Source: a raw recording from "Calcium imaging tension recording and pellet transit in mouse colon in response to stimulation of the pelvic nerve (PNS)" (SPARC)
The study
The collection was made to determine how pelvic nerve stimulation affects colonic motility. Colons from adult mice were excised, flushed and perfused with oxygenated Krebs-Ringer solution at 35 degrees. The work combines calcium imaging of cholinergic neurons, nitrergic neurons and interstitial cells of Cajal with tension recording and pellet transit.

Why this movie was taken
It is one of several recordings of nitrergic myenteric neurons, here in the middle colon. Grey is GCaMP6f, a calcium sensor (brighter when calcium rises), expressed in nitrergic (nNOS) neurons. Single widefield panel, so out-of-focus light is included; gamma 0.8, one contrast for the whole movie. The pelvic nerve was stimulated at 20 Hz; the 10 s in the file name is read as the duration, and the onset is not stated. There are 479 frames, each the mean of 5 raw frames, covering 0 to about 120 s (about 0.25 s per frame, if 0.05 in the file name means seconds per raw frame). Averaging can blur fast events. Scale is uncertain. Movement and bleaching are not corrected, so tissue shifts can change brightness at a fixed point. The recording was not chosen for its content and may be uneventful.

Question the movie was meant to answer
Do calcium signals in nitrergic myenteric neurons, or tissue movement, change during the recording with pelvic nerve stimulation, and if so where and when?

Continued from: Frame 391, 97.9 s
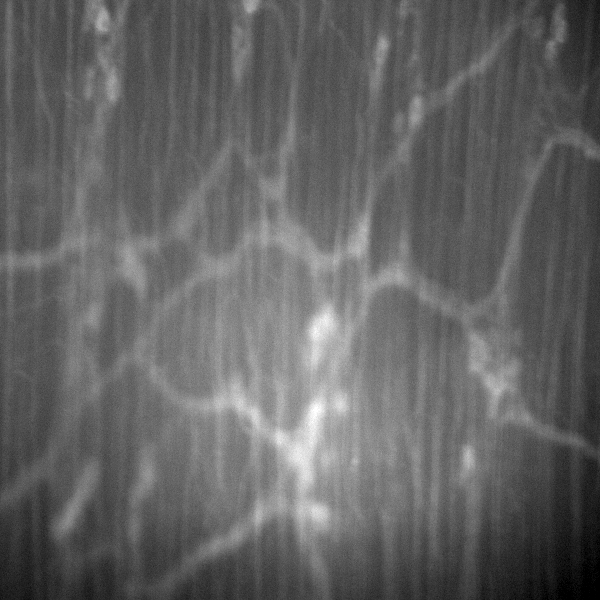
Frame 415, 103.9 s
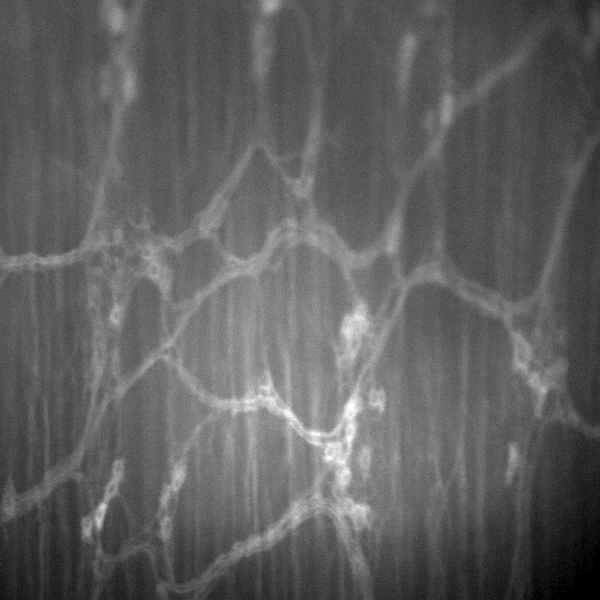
The wall turns at about 98-99 s and the patch lengthens again, so the last shortening was a strong cycle rather than the start of another large pull. Nitrergic ganglia creep back along the gut's long axis, then speed up after about 101 s. Those at the right travel two to three times as far as those at the upper left, widening left-right spacing by about 3-7%, while circular spacing hardly changes. Longitudinal muscle is probably relaxing or being pulled out, as in earlier lengthening phases, and the roughly 6 s shortening fits the early rhythm.

The wall also crosses the focal plane. Motor axons and neurons are crisp together at 98.9 s; axons then fade before the plexus, everything blurs briefly at 102.9 s, and the central and left plexus resharpens. That transient blur is probably a quick in-and-out movement.

Central neurons regain bright rims around dark nuclei at 98.9 s, so the diffuse glow at 97.9 s was probably defocus. The faint, individual flicker of cell bodies is at its early strength, so tonic nitrergic activity looks fully restored, with no larger transient.

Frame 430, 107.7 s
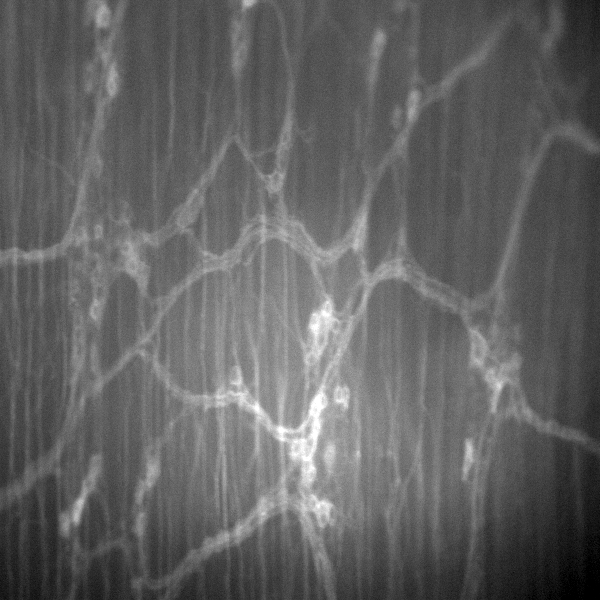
The wall turns again and begins another shortening phase, about 11 s after the one that started near 93 s, which supports a persistent motor rhythm. The nitrergic network stays almost still until about 104.5 s, slides fastest between roughly 105.5 and 107 s, then slows. Right-hand ganglia travel about twice as far as left ones, narrowing left-right spacing by about 6%, while circular spacing hardly changes. Longitudinal muscle is therefore probably contracting here, with neighbouring wall adding to the shift, but the rhythm's driver remains unknown.

A quick in-and-out movement again rides on the slide. Motor axons and central neurons are crisp together at 105.2 s; the central plexus blurs by 106.4 s, then regains cell rims by 106.9 s, while lower-left neurons stay soft.

The central ganglion looks somewhat brighter after refocusing and moving toward the better-lit centre. Its cells and strands change together, so this is no clear calcium transient, though a small rise cannot be excluded.

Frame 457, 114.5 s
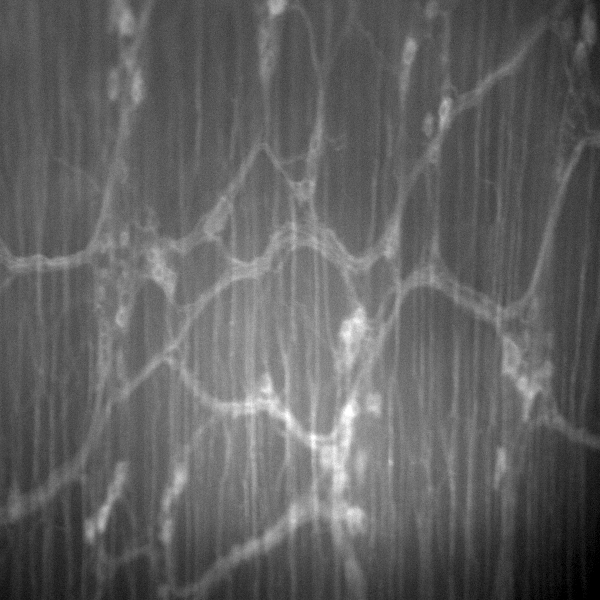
The wall completes its shortening phase near 109 s and slides back, about 10-11 s after the comparable turn at 98-99 s, so the motor rhythm continues. From about 109 to 112 s, right-hand nitrergic ganglia travel about half as far again as left ones, widening left-right spacing by about 2%; longitudinal muscle here is probably relaxing or being pulled out. After 112 s the slide speeds up, but left and right ganglia move almost equally, so neighbouring wall probably supplies most of this later shift. Circular spacing changes by no more than 1%.

The plexus also moves in depth. Neurons show crisp rims and strands split into axon bundles at 109 s, blur briefly at 110 s near the turn, then partly resharpen. By 114.5 s upper-right neurons are clear while central and lower ones blur and many motor axons stay thin and sharp.

Central neurons therefore dim most simply through defocus. Cell bodies keep their low-amplitude tonic flicker through the cycle, with no larger transient, so these small movements do not visibly recruit the nitrergic population beyond its ongoing activity.

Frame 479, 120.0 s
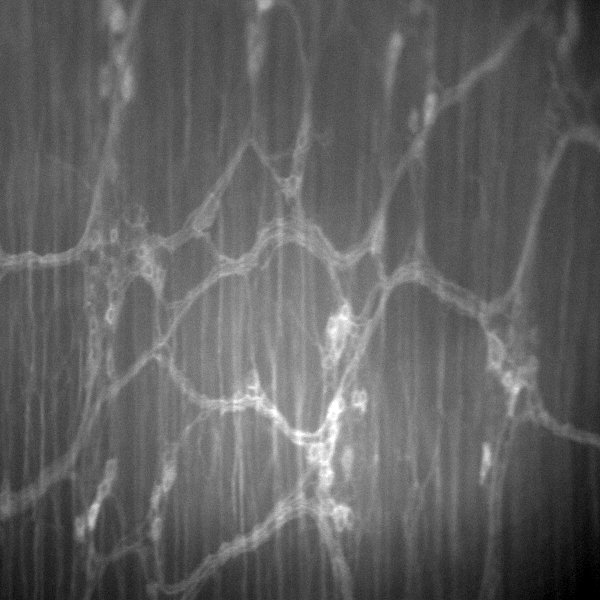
The last lengthening ends and a new shortening phase begins as the recording stops. Nitrergic ganglia complete the slide by about 116 s, hold nearly still, then travel back from about 118 s, with right-hand ganglia going somewhat further than left ones. Left-right spacing widens by about 1% and then ends about 1-2% narrower than at 114.5 s, while circular spacing barely changes, so longitudinal muscle is probably contracting here again. The turn comes about 12 s after the one near 104.5 s, within the loose rhythm.

Depth changes quickly around the turn. Motor axons are crisp at 116.2 s, central and lower neurons regain rims at 117.2 s, both layers blur at 118.2 s, then the plexus resharpens. The focal plane probably passes from circular muscle through the plexus and beyond, then returns.

Central neurons look alike at 117.2 and 120 s, so their brightening since 114.5 s is best explained by refocusing. The recording ends with the rhythm running and cell bodies still flickering faintly as at the start: the nitrergic network has returned to its tonic state after the large contraction.

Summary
Nitrergic myenteric neurons sit in small ganglia linked by axon bundles, with probable motor axons crossing at a separate depth in circular muscle. Their cell bodies are tonically active: once movement is followed, each flickers by about 1% of its brightness, largely independently, several times more than strands. In other work nearly all nitrergic neurons show such low-amplitude activity near 0.8 Hz between contractions (PMC11937701).

From 0 to about 32 s the wall slid along the gut's long axis and back every 10-13 s, with little circular change. Just after 32 s one large contraction began. A fast long-axis pull to about 37 s came first; from about 43 s the circular axis shortened, staying about 11% short from 51 to 58 s while the long axis stretched by up to a third. From about 59 s circular length recovered, and the patch was back near its earlier shape by 72 s. The rhythm then resumed to 120 s.

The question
Partly answered. Tissue movement changes clearly at about 32 s, across the whole plexus, for about 40 s. This file has no stimulus marker, but the published protocol stimulates at 30 s (PMC11937701) and other recordings in the set also break into large movement at about 30-36 s, so it is very probably the pelvic nerve response.

Nitrergic calcium changes in two ways. One neuron in the right-hand ganglion brightens between about 35 and 36 s and is still bright at 43 s, while its neighbour fades. Later, at about 73-87 s, tonic flicker is roughly a quarter weaker than before, recovering by about 92 s. Slow brightness changes elsewhere mostly follow focus and position. Activity of most cells during the contraction cannot be read through blur and movement.

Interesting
1. Tonic nitrergic flicker weakens after the contraction and then recovers. It may be the tail of the silencing reported for many nitrergic neurons during contractions. Fairly sure of the flicker, moderately sure of the dip. Full-rate imaging with a calcium-insensitive reference label would test it.

2. The contraction has an order: long-axis pull first, circular shortening about 11 s later. This fits longitudinal muscle leading circular muscle, as in spontaneous neurogenic contractions, but muscle is not labelled here. Sure of the deformation, less of the layers. Muscle calcium imaging with tension recorded along both axes would test it.

3. The rhythm runs before and after the contraction. It may come from a muscle or interstitial-cell pacemaker, since small mid-colon movements survive tetrodotoxin in other work, though at about twice this rate. Source unknown; tetrodotoxin here, with interstitial-cell imaging, would tell.

4. A neuron in the central column that stays intense at 51-60 s has no more contrast than it had before 30 s, so it is probably just rich in sensor; confidence moderate.

